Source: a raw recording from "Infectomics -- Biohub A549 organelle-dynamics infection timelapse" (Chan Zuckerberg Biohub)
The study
Live A549 human lung adenocarcinoma cells carrying a fluorescent reporter are imaged over time on Mantis, a label-free and light-sheet fluorescence microscope. The collection compares the reporter in uninfected, Zika-infected and dengue-infected cells (both viruses at MOI 5).

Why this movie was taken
It is one of 12 uninfected control fields (wells B1 and B4); no virus or vehicle was added. Nobody chose it for what it shows, and it may be uneventful. Top panel: fluorescence, green = G3BP1, a cytosolic protein that gathers in stress granules. Magenta is assigned to a viral sensor, but these cells appear to lack it, so magenta is only background. Bottom panel: label-free phase of the same field, one plane; not recorded in frame 2. There are 22 frames, 27.8 min apart, from 5 h to 14.73 h after the plate's other wells were infected (assuming the archive's time is that of the first frame). Scale 0.190 µm per pixel, about 167 µm across. Fluorescence is a projection that may miss part of the cells' depth, shown with gamma 0.7 and fixed contrast; bright parts can saturate. Bleaching, drift and focus are uncorrected. Other B1 fields may show the same cells.

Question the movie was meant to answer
Without virus, how are G3BP1 distribution, cell shape and cell behaviour over these hours, as a baseline for the infected wells?

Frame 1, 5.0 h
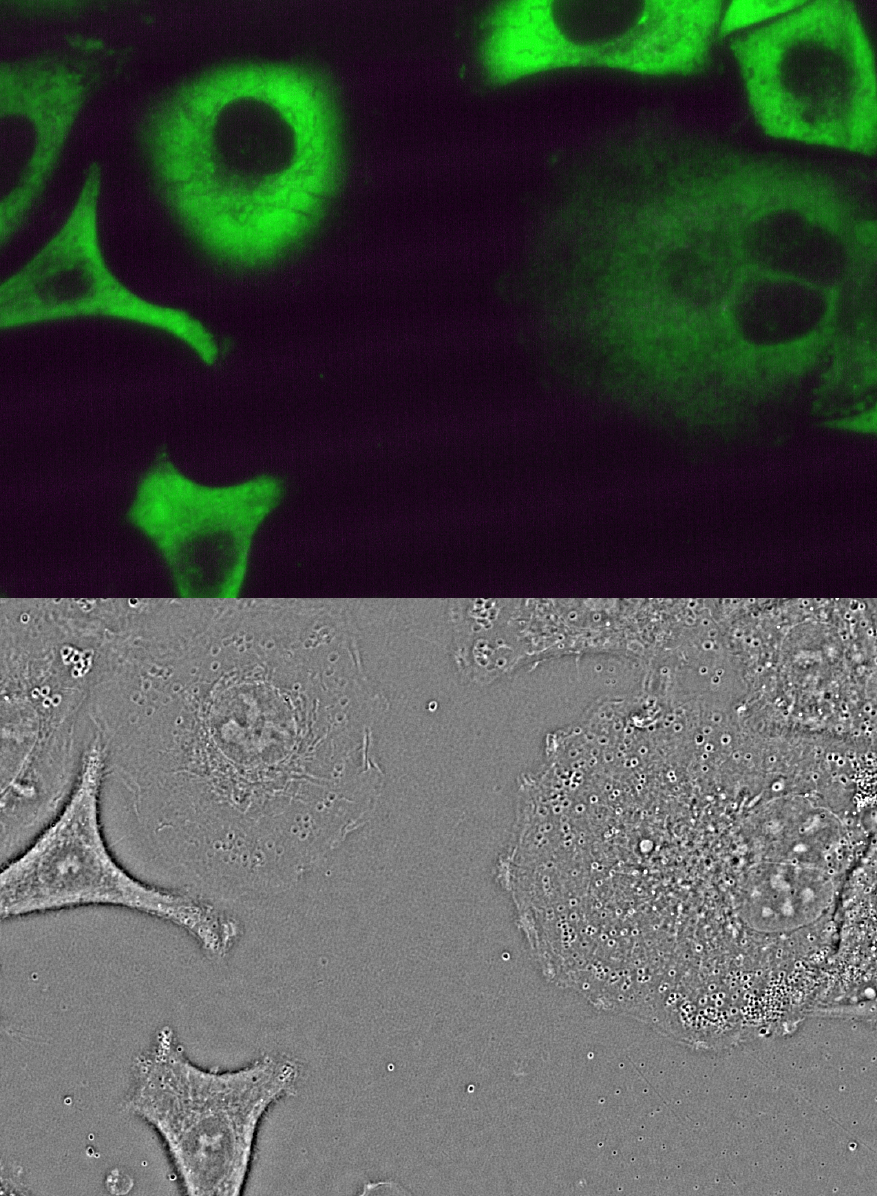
These are A549 lung adenocarcinoma cells growing sparsely, with open substrate to crawl into. Their G3BP1 reporter reads out translational stress. G3BP1 is an RNA-binding protein that is normally dissolved in the cytosol. From other work, when stress kinases phosphorylate eIF2α and ribosomes run off mRNAs, the exposed RNA drives G3BP1 to condense into stress granules within tens of minutes. Zika and dengue can trigger or suppress this response, so these uninfected cells show what G3BP1 does without virus.

At 5 h the cells look unstressed: G3BP1 fills the cytoplasm and is largely excluded from nuclei. The exceptions are sparse: a few tiny cytoplasmic dots in a dim cell overlapping the giant cell, and a bright speck at the nuclear rim of the brightest cell. They could be small condensates or dense cytosol, but they are too few and too local for a general stress response. Fine dark streaks in the rounded, well-spread cell are probably mitochondria or other organelles displacing cytosol, since phase shows filaments around its nucleus. Its thin lamella reaches well beyond the bright G3BP1 region, so signal partly follows cell thickness.

The cells vary widely. Two compact cells have concave edges strung between narrow protrusions, a shape typical of contractile, motile cells. A huge flat cell holds two adjoining nuclei with prominent nucleoli and many vesicles or lipid droplets; it probably failed cytokinesis or fused earlier. Its dim G3BP1 could reflect thinness, low expression, or both.

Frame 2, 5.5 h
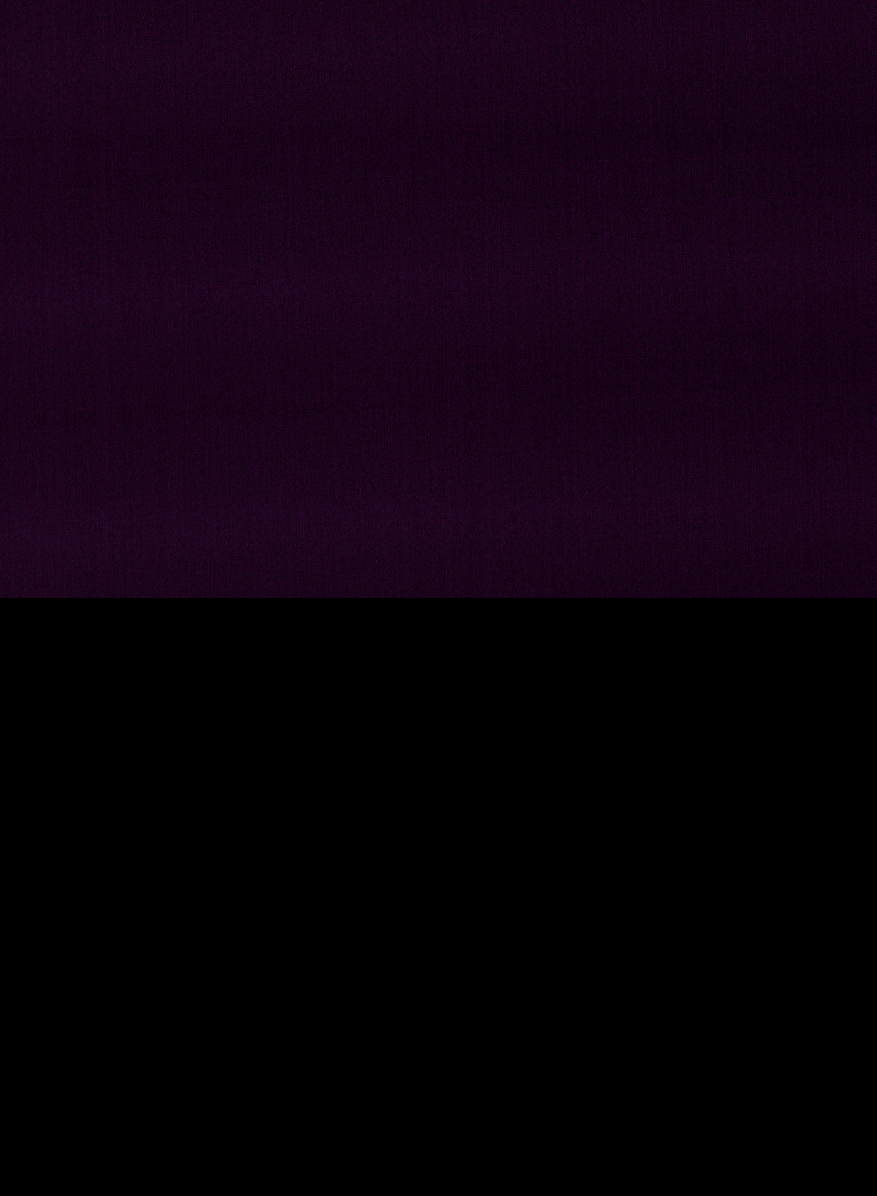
The cells' state at 5.5 h is unknown, because this time point holds no usable record of them. G3BP1 signal is missing from every cell at once, including the brightest, and phase was not recorded, so this is almost certainly a failed acquisition rather than a response. No biological process would produce this pattern: bleaching or protein turnover would leave dim cells, death or detachment would leave remnants or debris, and stress granule assembly would gather G3BP1 into bright foci rather than abolish it. Only the featureless background of the viral-sensor channel remains, with no cell outlines in it, which fits cells that lack that sensor.

The gap matters for the baseline. The next usable frame should come nearly an hour after the first, and from other work stress granules can form and dissolve within that time, so a brief episode here could go unseen. Crawling and shape change across the gap can be judged only by their net result.

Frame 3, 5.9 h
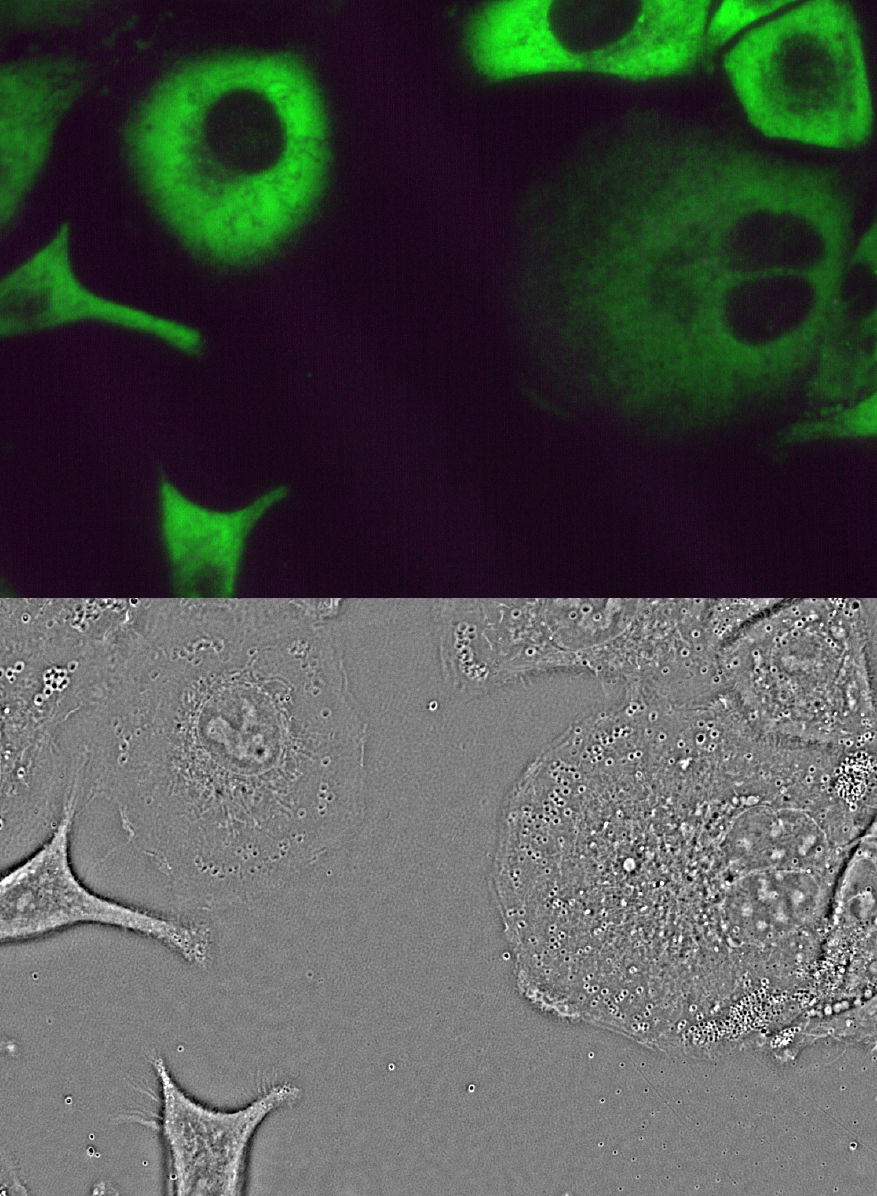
Every cell is back with G3BP1 in its cytoplasm, confirming that the 5.5 h blank was a failed acquisition: cells could not lose and remake this much protein in under half an hour. G3BP1 is again mostly diffuse and kept largely out of nuclei. The tiny dots in the dim cell and the speck at the bright cell's nuclear rim remain, but nothing similar has spread, so nothing suggests a sustained translational arrest. A short stress episode inside the gap remains possible.

The lower compact cell has pulled back across the gap: its nucleus, in view at 5.0 h, is now mostly out of view, and its broad left lobe has collapsed to a narrow corner. Fine fibres project from that flank. They are probably retraction fibres, membrane tethers left on the substrate as an edge pulls back, and the retreat favours them over filopodia. Both compact cells still look contractile, with concave edges between anchored protrusions.

The giant binucleate cell has a thickened patch on its outer margin, probably a ruffle, and a faint arc of G3BP1 lies at the same place. That supports thinness as part of why its lamella is dim, but does not rule out low expression.

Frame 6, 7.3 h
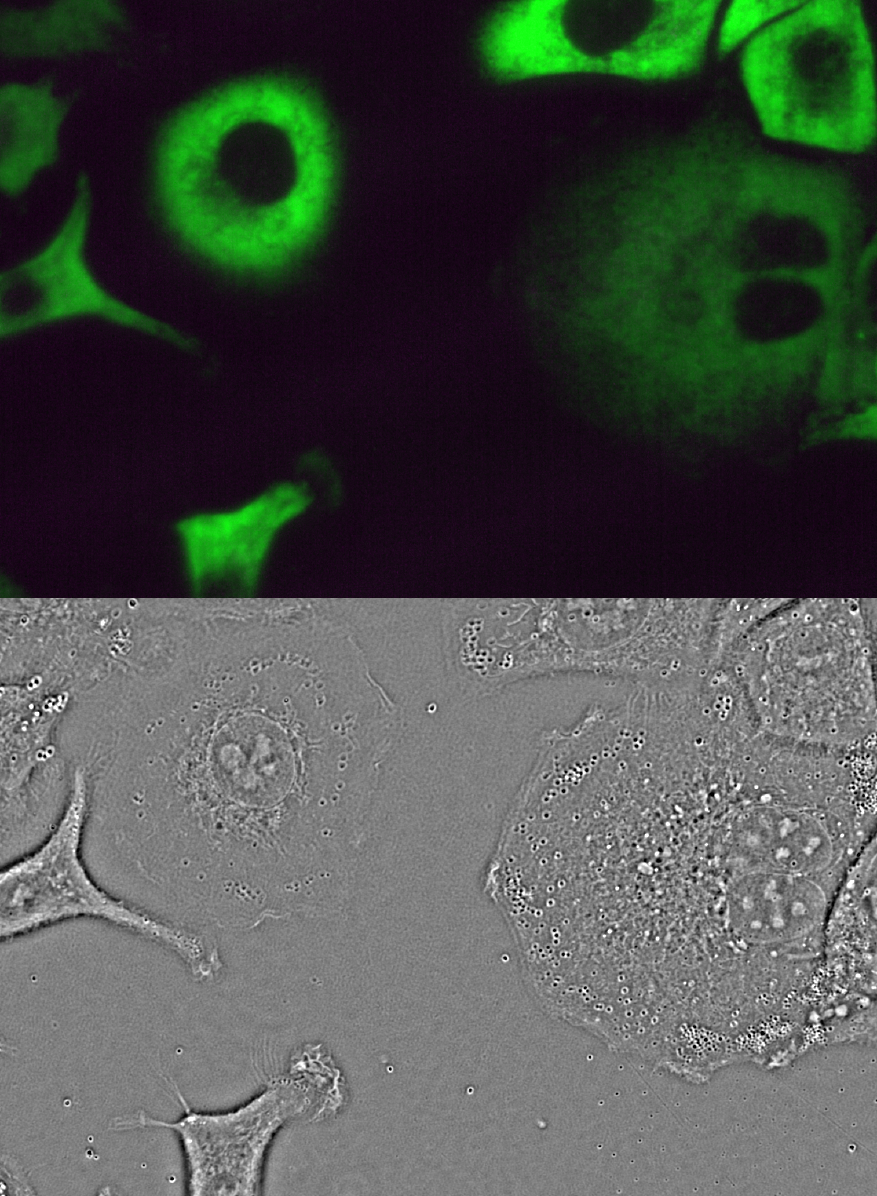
The cell at the left margin probably rounds up for mitosis. At 6.4 h it is flat; by 6.9 h it has collapsed to a smooth, taut, curved edge ringed by long radiating fibres, its former broad sheet of G3BP1 gone; by 7.3 h it re-enters with a jagged, spiky edge as if respreading. Collapse and return within about an hour fit mitotic rounding on retraction fibres better than ordinary crawling. Most of the body lies out of view, so a simple contraction cannot be excluded and no division is seen.

The lower compact cell meanwhile switches its leading edge. At 6.4 h its left arm extends with a ruffled tip while the right arm thins to a thread. By 6.9 h the left arm has pulled back and the right one has thickened, and at 7.3 h the right arm ends in a broad ruffling fan. Fine fibres remaining at the abandoned corner support the retraction-fibre reading. Probably the arms compete for Rac-driven actin assembly while Rho–myosin contraction withdraws the loser. The dim G3BP1 in the fan fits cytosol in a thin sheet.

The spread cell makes brief ruffles at different points on its rim, and the giant cell's ruffling also shifts along its margin, without either cell clearly relocating.

G3BP1 stays diffuse apart from a few dots in the dim cell, so this vigorous remodelling proceeds without a visible stress-granule response.

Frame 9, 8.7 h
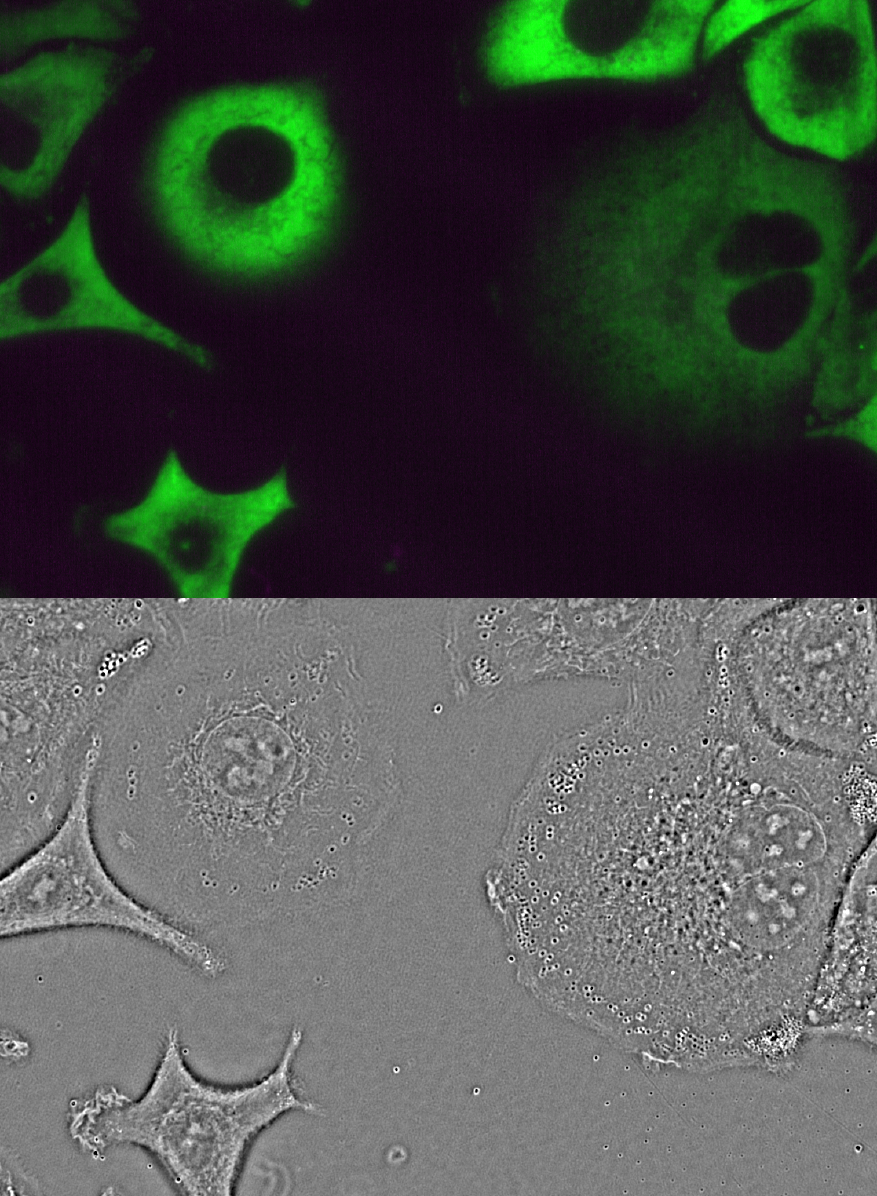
The lower compact cell abandons the right-hand fan it had just built, so its earlier switch was not a lasting choice of direction. By 7.8 h ruffling has restarted on the left while the right fan shrinks. At 8.2 h two left-hand lobes ruffle together, and by 8.7 h one remains, the other having narrowed to a pointed, probably adhesion-anchored arm. Rac-driven protrusion probably flares locally without one front suppressing the rest. The cell body recovers ground rather than gaining it: its nucleus, pulled out of view since 5.9 h, is back close to where it lay at 5.0 h.

The cell at the left margin spreads furthest, up to the round cell, with its nucleus in view and excluding G3BP1. A flat cell with an intact nucleus so soon after rounding fits a daughter respreading after mitosis, though its division lay out of view. The upper compact cell keeps its arms, and the giant cell's two nuclei shift and tilt slightly.

G3BP1 stays diffuse in the cytoplasm of these cells. A single dot persists over the lower cell's nucleus from 7.8 h; that nucleus was largely out of view just before, so the dot may be older. It is probably cytosol in a nuclear fold, though a lone condensate is possible; it is unlike the many cytoplasmic granules of a stress response.

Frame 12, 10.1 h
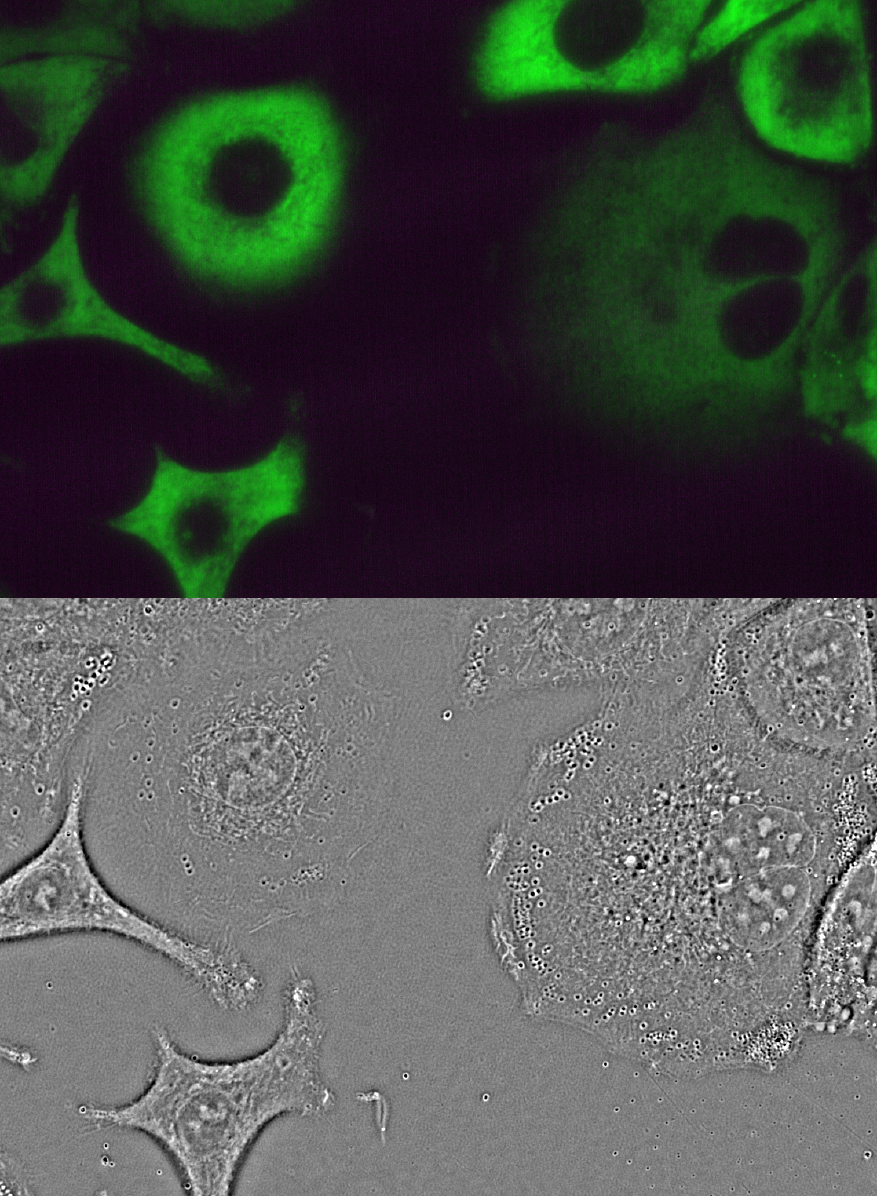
The lower compact cell swings its protrusion back to the right, its third reversal, so its actin fronts still flare and collapse without settling. By 9.2 h the left ruffle has shrunk while the upper-left arm tip and right flank ruffle. The right side then broadens, and by 10.1 h it extends an arm toward the upper compact cell.

That neighbour withdraws its upper arm by 9.6 h, leaving fine fibres behind, and rebuilds it along the same line by 10.1 h. The surviving tethers probably provide adhesions that guide regrowth. Its right arm meanwhile fans out toward the lower cell, though the two tips remain separated. The giant cell keeps ruffling around its margin without relocating.

G3BP1 remains mostly diffuse, and the lower cell's nuclear dot persists but fades. The dim cell beside the giant cell still carries a few small cytoplasmic dots, as it has since 5.0 h, with about five resolved at 10.1 h. Their number and place vary between frames without growing into larger granules. They could be small condensates, or brighter material in overlapping cells; nothing similar spreads through the other cells.

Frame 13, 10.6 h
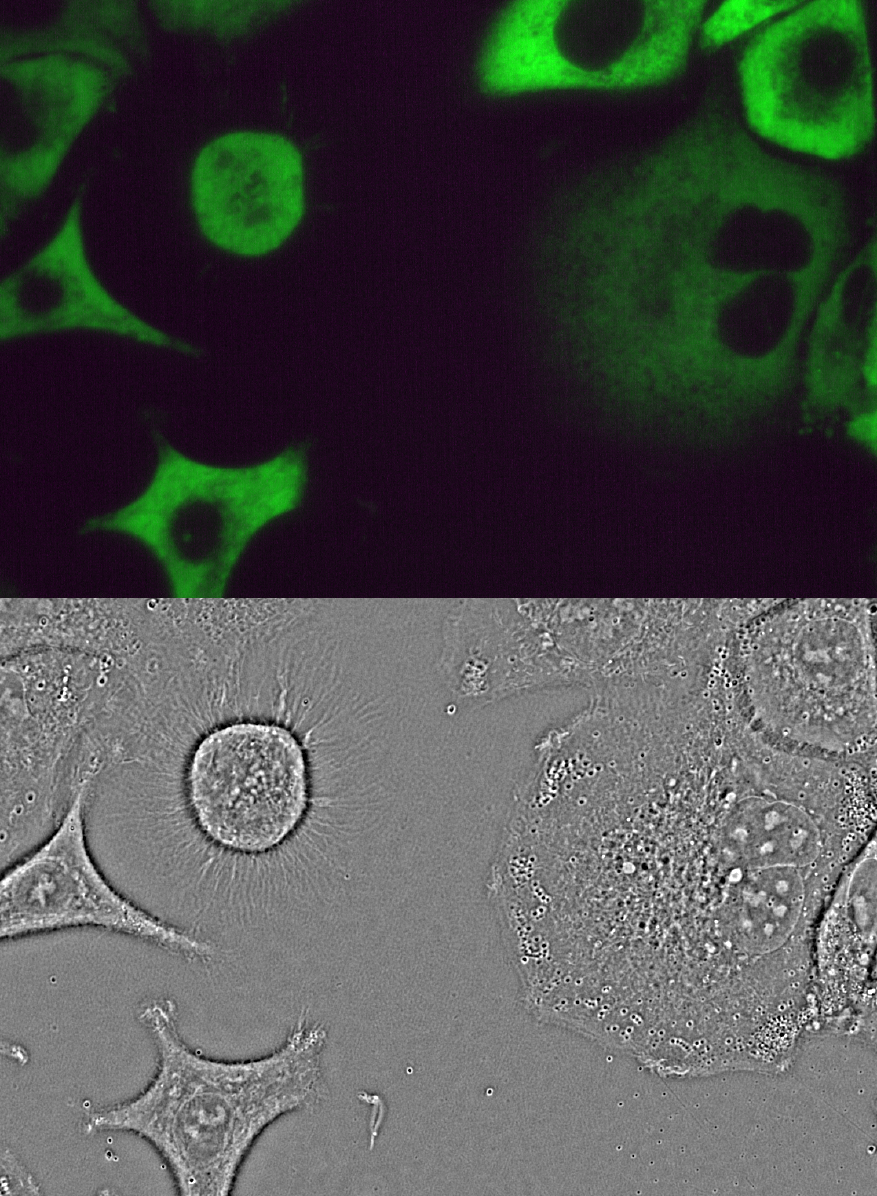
The round, well-spread cell enters mitosis, and its nuclear envelope breaks down within this 28-minute interval. At 10.1 h its nucleus still excluded G3BP1. Now the nuclear boundary is gone and G3BP1 fills the cell except for irregular dark patches, probably condensed chromosomes not yet aligned on a clear plate, which suggests prometaphase. From other work, Cdk1 drives envelope breakdown and adhesion disassembly (PMC9106588), while cortical myosin and osmotic pressure round the cell. Its broad lamella has collapsed to a body about 21 by 23 µm, held by radiating retraction fibres that mark its former footprint and can help orient the spindle (PMC7614879). The smooth outline without blebs argues against apoptosis, and G3BP1 forms no bright granules.

The two compact cells lose their near-contact: the upper one's right arm narrows to a point, and the lower one's facing arm shortens while its upper-left arm regrows a ruffled tip. The lower cell's nuclear dot is distinct again, so its earlier fading was not lasting.

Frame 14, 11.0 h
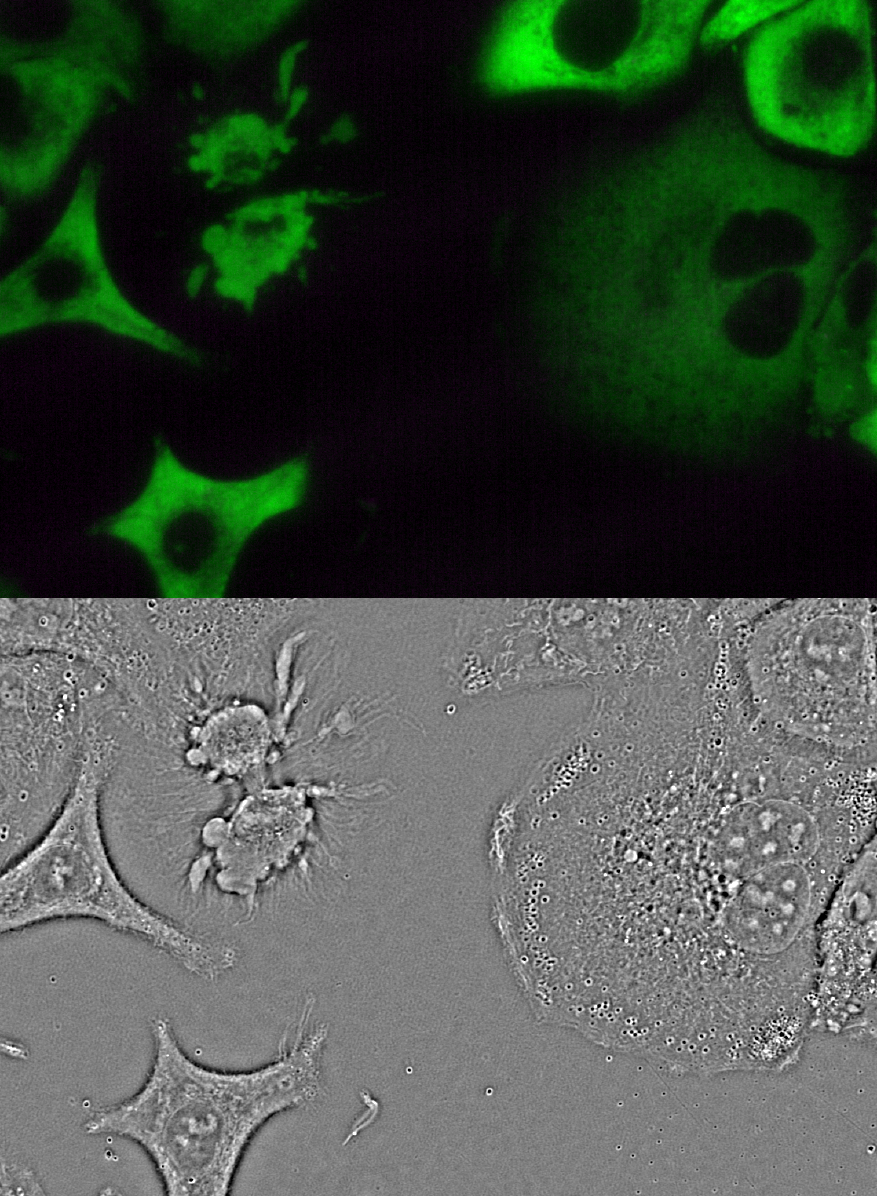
The mitotic cell divides: chromosome segregation and furrowing both fall within this interval, so it goes from an intact nucleus at 10.1 h to two daughters in under an hour. Such speed suggests that its spindle checkpoint was satisfied promptly. The daughters remain joined by a narrow neck in phase, probably the intercellular bridge, so abscission is probably not complete. Irregular G3BP1-poor patches in both are probably the segregated chromatin. Rounded blebs stud both cortices; from other work, these vent pressure as the actomyosin ring contracts. Paired bodies and a neck favour cytokinesis over apoptosis. Blade-like protrusions containing G3BP1 already reach into the old footprint, probably respreading along retraction fibres. The lower daughter looks larger, but unequal spreading could explain this.

G3BP1 forms no clear granules in either daughter. The upper compact cell broadens its right tip into a ruffle, while the lower one's upper-left tip narrows and its right arm bears long, thin fibres. Its nuclear dot fades again.

